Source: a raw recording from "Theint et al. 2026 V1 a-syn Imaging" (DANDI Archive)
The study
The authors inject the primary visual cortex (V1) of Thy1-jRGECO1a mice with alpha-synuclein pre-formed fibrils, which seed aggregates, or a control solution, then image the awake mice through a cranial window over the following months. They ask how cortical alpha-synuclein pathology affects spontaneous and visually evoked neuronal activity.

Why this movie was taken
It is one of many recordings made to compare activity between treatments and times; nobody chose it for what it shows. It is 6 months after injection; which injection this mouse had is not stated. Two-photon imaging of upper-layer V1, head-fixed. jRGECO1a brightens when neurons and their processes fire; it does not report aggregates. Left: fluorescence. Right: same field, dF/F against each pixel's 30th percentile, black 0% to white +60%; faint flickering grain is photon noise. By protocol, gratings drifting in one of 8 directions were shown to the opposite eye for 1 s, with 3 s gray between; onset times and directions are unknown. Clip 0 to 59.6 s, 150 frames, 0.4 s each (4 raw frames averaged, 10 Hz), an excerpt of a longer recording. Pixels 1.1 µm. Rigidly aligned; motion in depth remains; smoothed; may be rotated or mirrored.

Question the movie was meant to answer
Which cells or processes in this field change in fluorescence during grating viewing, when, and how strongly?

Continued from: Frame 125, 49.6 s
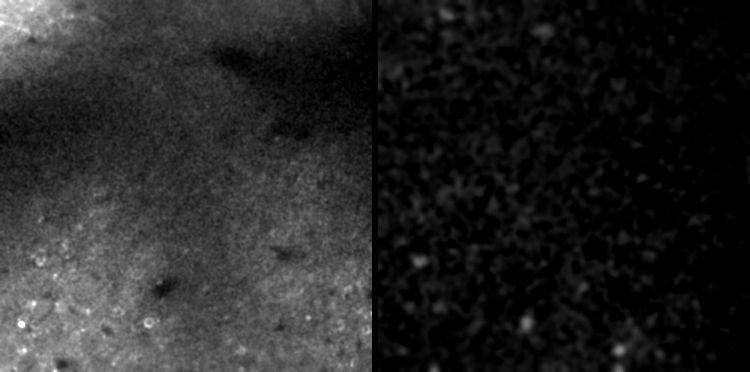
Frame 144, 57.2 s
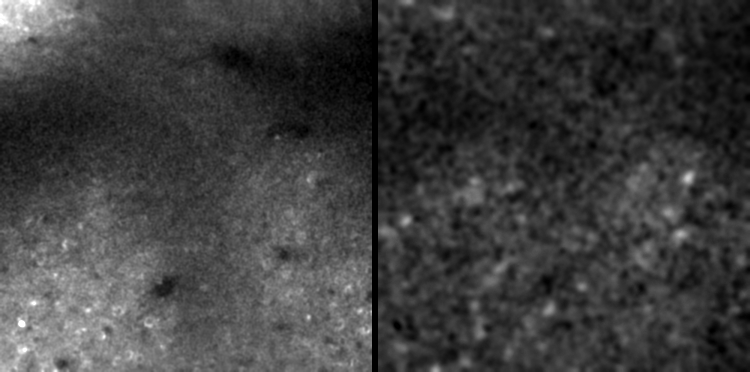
The local network alternates between near-silence and modest shared rises, and different sets of cells stand out. Two pyramidal somata lead the first: the one nearest the lower dark gap starts at 51.6 s, before the 52.0 s rise, stays near +60% until 52.8 s and is gone by 53.6 s, and one just beyond the vessel shadow peaks beside it at 52.0 s with a weaker neighbour. Both fired together at 20.0–20.4 s, 32 s or eight gratings earlier, and both keep the same positions, so a direction-selective grating response is now the best explanation, ahead of arrival in focus.

Between the rises the diffuse signal is low, about 5% at 54.0–54.4 s, but the soma below the lower gap that fired repeatedly in the 40s nears +60% at 54.4 s, with its ring bright around a dark nucleus. It also fired at 51.6 s. Its bursts follow no 4 s rhythm.

At 56.0 s several separate somata are active, one in mid-field and others low in the field, and one of the latter nears +50% at 56.8 s. A shared rise of about 13% follows at 57.2 s, strongest in neuropil flanking the vessel shadow. Three sites there lie near, but not on, the sites active at 52.0 s, so neighbouring cells are probably recruited.

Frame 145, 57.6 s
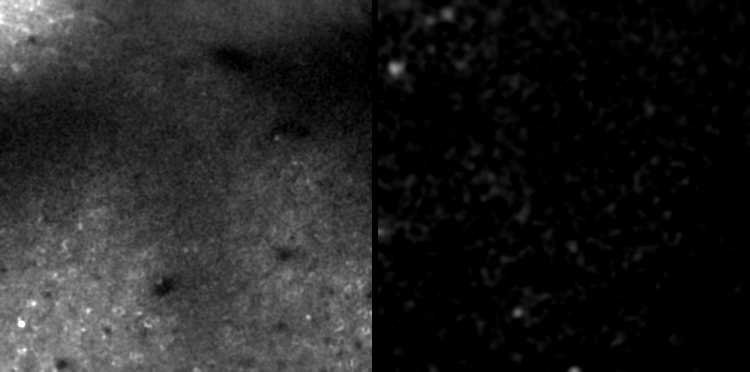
The shared neuropil rise ends almost completely within 0.4 s, with diffuse dF/F falling from roughly 13% to near zero. Several earlier rises ended almost as steeply, including those of 20.8, 36.4 and 49.2 s. Calcium clearance can account for it: in other work Thy1-jRGECO1a somata in V1 halve their signal in 0.1–0.2 s once the drive stops (PMC6181368), so input to the neuropil probably ceased abruptly. The group of somata active beside the vessel shadow at 57.2 s disappears too, as brief transients should. The rings hold their contrast across the step, so a large depth shift is not needed.

A few cell-sized sites stand against the silence. The strongest, in tissue beyond the upper vessel shadow, was not distinct at 57.2 s and reaches moderate dF/F, while a weaker neighbour persists; brief firing is plausible there. A new weak site near the lower dark gap could be firing or chance. Faint residual signal favours the same side as the strongest site, probably from local input.

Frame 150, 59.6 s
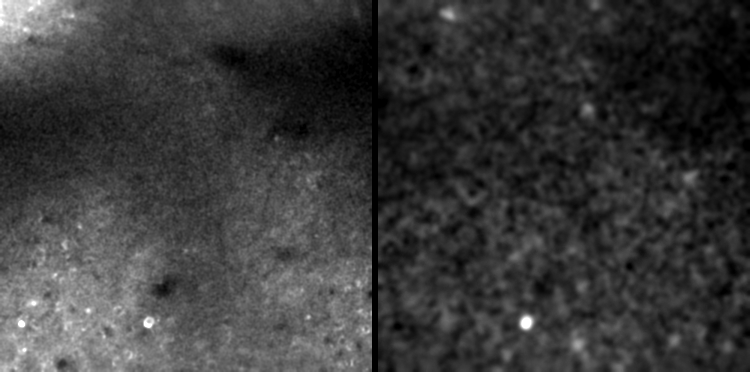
One pyramidal soma below the lower dark gap probably fires a spike burst that starts before the network's next shared rise. Its ring is already visible when dF/F is absent at 58.0 s. It is faintly raised at 58.8 s, nears or reaches +60% at 59.2 s and is strong at 59.6 s, when its raw ring is bright around a dark nucleus. This build-up within an already visible cell favours calcium entry over arrival in focus. It is the same cell that fired repeatedly from 41.6 to 54.4 s, so this is one more event in a long irregular run. The clip ends before its decay.

The rest of the field drops about 11% below baseline at 58.0 s, vessel-shadowed tissue included, deeper than early lulls partly because overall fluorescence has declined by about a tenth over the clip, perhaps through bleaching. Weak signal returns at 58.4 s in the lower tissue, opposite the side favoured at 57.6 s, then spreads by 59.6 s as a shared rise of about 11% with several weaker sites. Input to neuropil probably contributes. The same lower-tissue bias appeared at 26.4 s, 32 s before. This rise follows the 57.2 s one by about 2.4 s, so both cannot be grating onsets.

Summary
In upper-layer V1, pyramidal cells fire on a background of activity shared through the neuropil. jRGECO1a reports both, as brief somatic calcium transients and as diffuse neuropil brightening. About 30 shared rises, from a few per cent to just over 20% dF/F, alternate with near-silence, the largest at 0.0, 1.6, 3.6, 11.6, 28.0, 32.4 and 48.8 s. They reach vessel-shadowed tissue by a similar fraction; it looks weaker in dF/F only because dim tissue is damped. Fixed rings and puncta keep nearly constant contrast between quiet and active moments, so neuropil calcium explains the rises better than depth motion or a brightness gain, though small motion remains possible. Individual somata stand out at or near +60%, usually for 1 to 2 s, as expected for spike bursts and calcium clearance. Overall fluorescence falls by about a tenth, perhaps through bleaching.

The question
The movie answers this better than its missing stimulus times suggest. Activity at 82 sites repeats best at a lag of 32 s, the length of eight gratings (mean correlation 0.18, against 0.04 ± 0.02 when each site's 4 s blocks are shuffled), so directions were probably shown in a fixed order. Repeating cells include one below the vessel shadow (12.0, 44.0 s), the soma nearest the lower gap with a partner beyond the shadow (20.4, 52.4 s; the former also at 0.8 and 32.8 s), and a pair near the lower border (4.0, 36.0 s). Their displayed peaks range from roughly +40% to the +60% ceiling. Many peak within 0.8 s after a multiple of 4 s, so gratings probably began shortly before those times. The field itself has a weaker 4 s rhythm, about a tenth of its variance, so most shared rises are not explained by grating onsets. All four other grating recordings examined share the 4 s rhythm and three share the 32 s repeat; a black-screen recording has neither. With the injection unknown, nothing here bears on alpha-synuclein.

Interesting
1. The 32 s return of particular cells suggests direction-selective responses, and a low-field cell active at 12.0 and 28.0 s, 16 s apart, could be tuned to orientation. Confidence is high for the repeat, moderate for the tuning. Test it with the stimulus log and many repeats per direction.

2. One soma below the lower gap, quiet for most of the first 40 s apart from 6.0–7.6 s, fires at 41.6, 43.2–43.6, 46.0, 47.6, 51.6, 54.4, 56.8 and 59.2–59.6 s, without locking to 4 or 32 s. It is a different cell from the one at 28.0 s. Arousal or internally driven firing could explain it, as could altered excitability. Confidence is high for the identity, low for the cause. Compare it with running and pupil records, the black-screen sessions of this mouse and post-mortem phosphorylated alpha-synuclein staining.

3. Neuropil signal favours tissue beyond the upper vessel shadow at 16.4 and 48.4 s, and lower tissue at 26.4 and 58.4 s, and this regional balance also repeats best at 32 s. Stimulus-dependent local input could do this. In other work V1 neuropil responds to gratings and also fluctuates coherently without them (PMC5519560). Confidence is moderate. Map retinotopy and repeat with volumetric imaging and a calcium-insensitive reference fluorophore.

